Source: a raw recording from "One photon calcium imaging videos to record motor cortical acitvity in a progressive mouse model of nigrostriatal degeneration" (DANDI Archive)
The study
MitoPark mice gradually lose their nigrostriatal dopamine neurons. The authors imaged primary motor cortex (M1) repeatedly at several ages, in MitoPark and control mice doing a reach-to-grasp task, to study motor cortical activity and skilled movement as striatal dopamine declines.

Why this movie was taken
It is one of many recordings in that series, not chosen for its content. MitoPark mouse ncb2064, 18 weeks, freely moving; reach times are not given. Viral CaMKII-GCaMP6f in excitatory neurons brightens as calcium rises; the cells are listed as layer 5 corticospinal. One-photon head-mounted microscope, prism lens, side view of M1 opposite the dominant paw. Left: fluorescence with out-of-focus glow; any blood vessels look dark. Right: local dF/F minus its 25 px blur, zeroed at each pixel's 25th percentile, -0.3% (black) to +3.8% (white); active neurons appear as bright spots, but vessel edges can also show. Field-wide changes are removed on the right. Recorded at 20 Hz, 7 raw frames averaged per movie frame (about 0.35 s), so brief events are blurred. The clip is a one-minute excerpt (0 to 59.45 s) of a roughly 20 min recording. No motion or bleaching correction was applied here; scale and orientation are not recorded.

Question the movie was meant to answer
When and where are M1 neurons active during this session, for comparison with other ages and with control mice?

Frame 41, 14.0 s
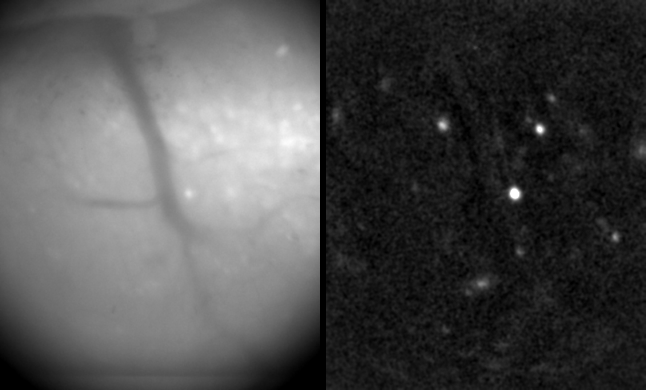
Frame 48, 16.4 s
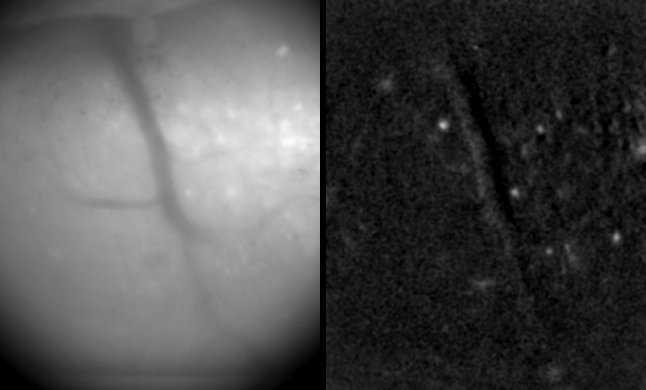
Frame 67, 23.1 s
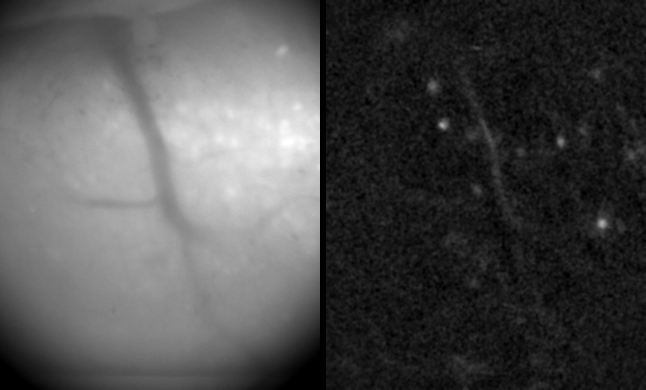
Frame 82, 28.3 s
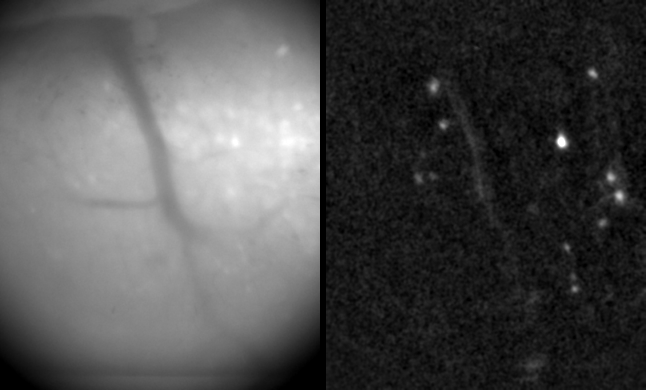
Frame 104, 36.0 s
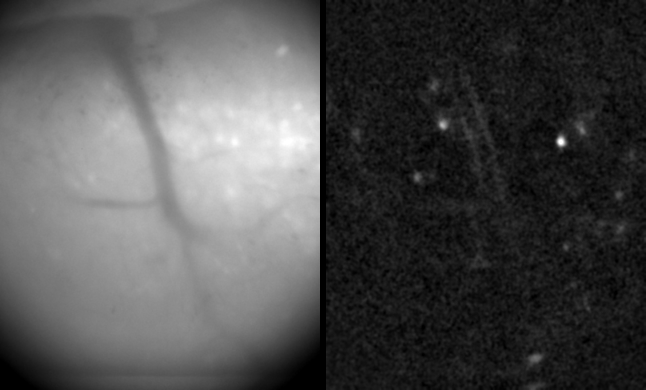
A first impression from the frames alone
A small group of neurons may be active together twice, about 23 s apart. Seen: at 13.3-14.0 s the neuron beside the large vessel, one upper cell in the brighter tissue and the broad source beside the thin lower vessel are all lit. At 37.1 s apparently the same three sites are lit again, and two of them are still lit at 38.8 s. The neuron across the vessel is on both times, but it is on for most of the clip and so adds little. The notes recorded only the repeat of the vessel-side neuron. Inference: this could be a recurring ensemble with shared input, perhaps linked to a repeated behaviour. The match is partial: the upper cell is also lit weakly at 30.4 s alone, and two coincidences can arise by chance.

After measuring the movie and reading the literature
Three spots in motor cortex brighten together twice
In one minute of recording from a parkinsonian mouse's motor cortex, the same three spots brightened together twice about 24 seconds apart, but two repeats cannot tell a real recurring group from coincidence, and loosely shared activity also appears in control mice.

Two things should be said first. The claim of a recurring group needs a test in the rest of the 20-minute recording and against reach times, and neither is available. And the nearest test in this minute, the number of triples active in two separated epochs, is not above chance (32 against mean 13.7, p 0.08).

What is seen is real. Three sources in M1 of one 18-week MitoPark mouse, A beside the large vessel, B in brighter tissue and C broad and lower, are active around 12-14 s and again around 37-38 s: 3 of 3 sites, 2 of 2 epochs, within 1 px. Image shifts stay below 0.4 px and tissue midway between the sites does not follow A. A has onsets only at frames 35 and 105.

The repeat is loose. C starts about 2 s before A in the first epoch but with it in the second. B also fires at frames 31, 88 and 142. Only 3 of the 9 sources recruited in the first window and 3 of the 10 in the second are shared. The seven-frame averaging could make cells look simultaneous within 0.35 s, but not produce that lead. The excerpt matters more: with two epochs, coincidence stays open. The cell across the vessel correlates 0.23-0.40 with the three when correctly centred, and is on for most of the clip.

Evidence for shared drive is collective. Well separated correlated triples number 17 here against about 4 in shifted traces, and exceed every shifted set in 6 of 6 movies, by raw, detrended and onset traces. A-B-C is one of the 17. But about four are expected by chance, and a planted-group control shows the count detects eight planted groups (96%) far better than one (12%, against 8% with none). The triple's own p of about 0.001 was obtained after choosing it by eye, and every shifted set contained one as correlated. The overlap of the windows has p 0.052.

Because the excess is in 2 of 2 control movies as well as 4 of 4 MitoPark movies, a parkinsonian cause has no support; six clips are not a group comparison. The source paper reports no group difference in pairwise correlation. The nearest known paper opened is PMC10175564, on co-active corticospinal neurons in trained mice; nothing general is left as new.

My judgement: loose shared drive about 50%, selected coincidence about 45%, artefact about 5%. Cause, mechanism and behaviour are untested. The deciding step is to fix this triple and test it in the other nineteen minutes, then align to reaches.

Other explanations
1. Coincidence selected after the fact (about 45%). For: 2 epochs only; overlap p 0.052; two-epoch count p 0.08; shifted data contain triples as good; GCaMP decays over seconds (established). Against: hypergeometric overlap p 0.011 (post hoc); overall excess of correlated triples.
2. Recurrent ensemble with reproducible timing tied to reaching (about 5%, within the 50%). For: A fires only at these two times. Against: C leads by about 2 s once only; B fires alone at 31, 88, 142; only 3 of 9 and 3 of 10 recruited ROIs shared; reaches untested.
3. Parts of one neuron or optical crosstalk (about 3%). For: C is broad and out of focus. Against: B and C each have onsets without A; midpoints do not follow A.
4. Motion or display artefact (about 2%). Against: small shifts and low site-shift correlations; transients present in the registered left panel.
5. Abnormal parkinsonian synchrony: no support. The triple excess is in 2 of 2 control movies and 4 of 4 MitoPark movies, 5 mice with one recorded twice... that is 6 clips, not a group comparison. The source paper found no group difference in pairwise correlation.

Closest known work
Nearest: PMC10175564 (passages opened): corticospinal calcium imaging in mice, pairwise co-activation and ensembles active in successful precision pulls. Same cell class and co-activity; differs in having movement times and no dopamine loss.
PMC13252005 (source, passages opened): same data and pairwise synchrony; repeated groups not reported in what I read.
PMC6757377 (passages opened): layer 5 corticospinal neurons form co-active groups by spinal target; slices.
PMC8376248 (passages opened): repeating ensembles tested against circular shifts; visual cortex layer 2/3, tracked over weeks.
Left as new: only that these three sites overlapped twice in this minute, which is not a general result.

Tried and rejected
- Population-vector recurrence: best repeat not above shifted traces in any of 6 movies; no planted case, so inconclusive. The 99th percentile of the same measure was above shifted traces in 5 of 6.
- Maximum number of cells sharing onsets at two times: observed 3, shifted mean 4.2; it found planted groups of 8 or 10 (100%) but 4 or 6 in only 2.5%, so it is blind to a group of three. Its companion, the fraction of time pairs sharing >=3 cells, was not raised here (p 0.32), was raised in 4 of 5 other movies including both controls.
- Planted control for the triple count: a planted two-transient triple passes r>=0.66 in 76-84% of cases; the count test fires for 1, 4 or 8 planted groups in 12%, 52% and 96%, and for none in 8%. It detects several groups, not one, so it cannot certify A-B-C.
- The two-epoch count had no planted control; p 0.08 is inconclusive.
- Best-triple onset surrogates returned nan; not used.
- D correlations of a check withdrawn (off-centre ROI), replaced by a check.
- 16-week registration: shift (-75, -69) px, image correlation 0.47, vessels do not match; abandoned.
- ROIs are intensity peaks, not CNMF cells; neuropil may inflate counts.

